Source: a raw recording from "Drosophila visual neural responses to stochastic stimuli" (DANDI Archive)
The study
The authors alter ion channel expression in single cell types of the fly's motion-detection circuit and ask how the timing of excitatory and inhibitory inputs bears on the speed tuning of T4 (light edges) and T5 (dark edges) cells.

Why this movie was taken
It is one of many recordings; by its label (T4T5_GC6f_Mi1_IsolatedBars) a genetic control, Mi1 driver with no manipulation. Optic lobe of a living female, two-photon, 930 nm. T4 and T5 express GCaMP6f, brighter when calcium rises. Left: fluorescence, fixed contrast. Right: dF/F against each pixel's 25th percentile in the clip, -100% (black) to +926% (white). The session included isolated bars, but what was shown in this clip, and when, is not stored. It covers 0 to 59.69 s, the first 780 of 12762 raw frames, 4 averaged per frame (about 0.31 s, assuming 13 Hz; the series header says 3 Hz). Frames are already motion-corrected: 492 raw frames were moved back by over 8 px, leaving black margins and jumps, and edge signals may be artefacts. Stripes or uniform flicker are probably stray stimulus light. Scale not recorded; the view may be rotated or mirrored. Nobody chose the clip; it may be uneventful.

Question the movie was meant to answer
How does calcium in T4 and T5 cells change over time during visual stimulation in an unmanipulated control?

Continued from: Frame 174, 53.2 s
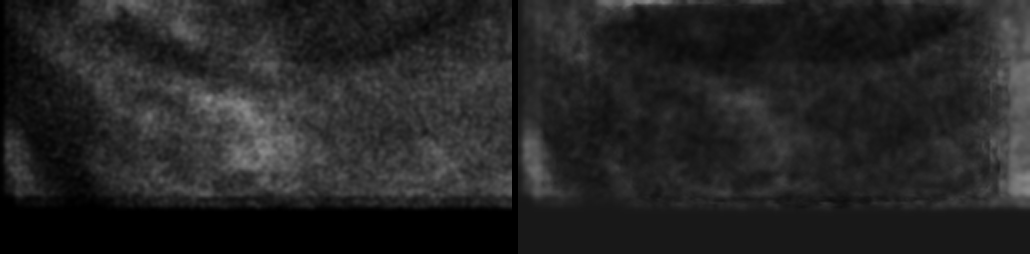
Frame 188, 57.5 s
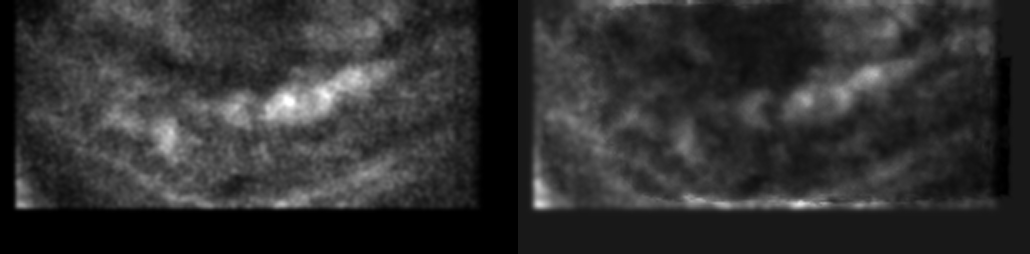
T4/T5 neurites at the bend hold raised calcium for about three seconds, and then a strong chain forms along the opposite arm in the band beside the dark strip. At 54.2 s the paired clusters and a group in the next band outward are bright in both raw fluorescence and dF/F, above anything focus alone gave them earlier, and they stay moderately raised to 56 s. A clump far along the opposite arm is visible at 54.5 to 54.8 s and fades by 55.4 s. A compact cluster in the outward band then brightens from 55.4 s, is intense at 56.0 s and is gone by 56.6 s, at the same place as the brief spot near 32 s, consistent with a repeated response in a few terminals. Its loss coincides with blur.

From 56.6 to 57.5 s, neighbouring terminals in the strip-side band are excited together, with weaker streaks in outer bands. No front advances along one band as in the four waves, so this is not clearly a sweep; perhaps a stimulus of another orientation drives adjacent columns nearly together. Sharper focus at 57.5 s probably exaggerates the growth.

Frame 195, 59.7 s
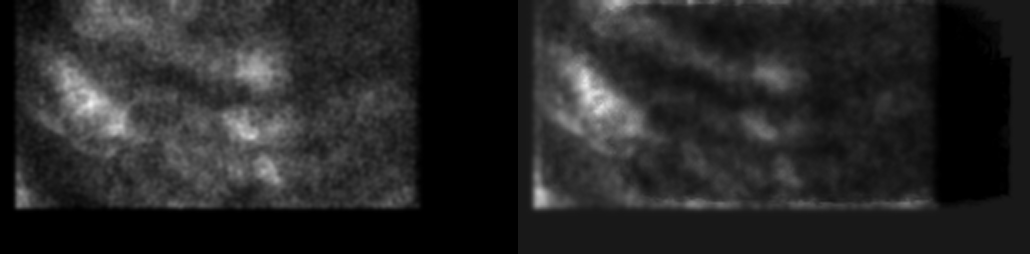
T4/T5 calcium activity withdraws from the chain along the opposite arm, holds near the bend in several bands, and then appears strongly on the first arm. The chain persists through 58.5 s, but by 59.1 s its outer terminals have dimmed, leaving clusters nearest the bend. A broad patch across the dark strip is visible from 58.2 s and clear by 59.1 s. By 59.7 s this patch, the bend cluster and a smaller outer cluster form a row across the bands. If the bands are layers, cells with different preferred directions are probably responding to the same part of the scene.

On the first arm, neurites are faintly raised at 59.1 s and form a large, intense patch by 59.7 s in both raw fluorescence and dF/F. It is unlikely to be the chain carried through the bend, because it lies farther outward, in the band of the two forward waves and at their starting place. The whole pattern from 58.2 to 59.7 s closely resembles that from 9.2 to 10.8 s, just before and at the start of the first forward wave. The stimulus cycle, about 49 s long, is therefore probably beginning again; another control fly restarts its first-arm wave at 59.7 s too. Blur at 59.4 s blurs the onset, and the clip ends before any advance or decay.

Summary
T4 and T5 cells compare excitation and inhibition from neighbouring points of the eye, so (from other work) preferred-direction motion depolarises them and lets calcium in. GCaMP6f reports this in bent bands, probably lobula plate terminals. Most neurites were near rest until about 7 s, then local groups in several bands rose to about 10 s. Four travelling waves stand out. Two ran from the first arm through the bend to the opposite arm (10.8-13.2 s and 23.1-25.2 s), in a band just outside the paired clusters. Two ran the other way (32.9-35.4 s and 45.2-47.7 s), in the adjacent band bordering the dark strip. Each took roughly 2 to 2.5 s to cross the visible arc. Between them activity was low (notably 17.5-22.8 s) or local and spread over several bands (28-32, 49-51 and 52.6-59 s). At 59.7 s the first-arm patch probably marks a third forward wave. Five other control flies show the four waves in the same order at about the same times, so they are almost certainly driven by a shared stimulus programme, probably moving edges or bars. Movement and focus changes limit amplitudes.

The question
The movie answers this largely in outline. In this control, T4/T5 calcium changes as brief rises that pass from column to column over a low resting level. Forward waves gave about 1.7-1.9 dF/F in the outward band and much less beside the strip; reverse waves gave about 2 beside the strip and 0.2-0.6 in the outward band. This is the pattern expected of direction-selective subtypes sorted into adjacent layers. The second forward wave was less exclusive, as both bands responded on the opposite arm. Mid-band groups rise within about 0.3-0.6 s and mostly fade in about a second. The movie cannot say what was shown at each moment, separate T4 from T5, or measure speed tuning. Without a manipulated fly, it also cannot show that this timing is normal.

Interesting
1. Opposite directions use neighbouring bands. In other work, front-to-back and back-to-front T4/T5 axons end in layers 1 and 2 (PMC5582866), so these bands are probably those two layers. Confidence is high for the segregation, which also appears in the other controls, and moderate for the layer names. Test with layer-specific drivers and edges of known direction.

2. Same-direction waves come about 12.3 s apart, and the pattern at 58.2-59.7 s matches 9.2-10.8 s, suggesting a cycle near 49 s. The shared timing across flies argues against the fly's internal state. The two waves of a pair may be a light and a dark edge, activating T4 and then T5; that is a guess. Times assume 13 Hz. Test by aligning to the stimulus log and silencing T4 or T5 alone.

3. The far opposite arm stays raised for about two seconds after both forward waves, but empties within about a second when a reverse wave starts there. Since the same columns do both, direction or layer may matter more than location, perhaps through inhibition or where the edge stops. Confidence is low, given margins and focus. Test with edges crossing well beyond these columns and a calcium-independent red marker.

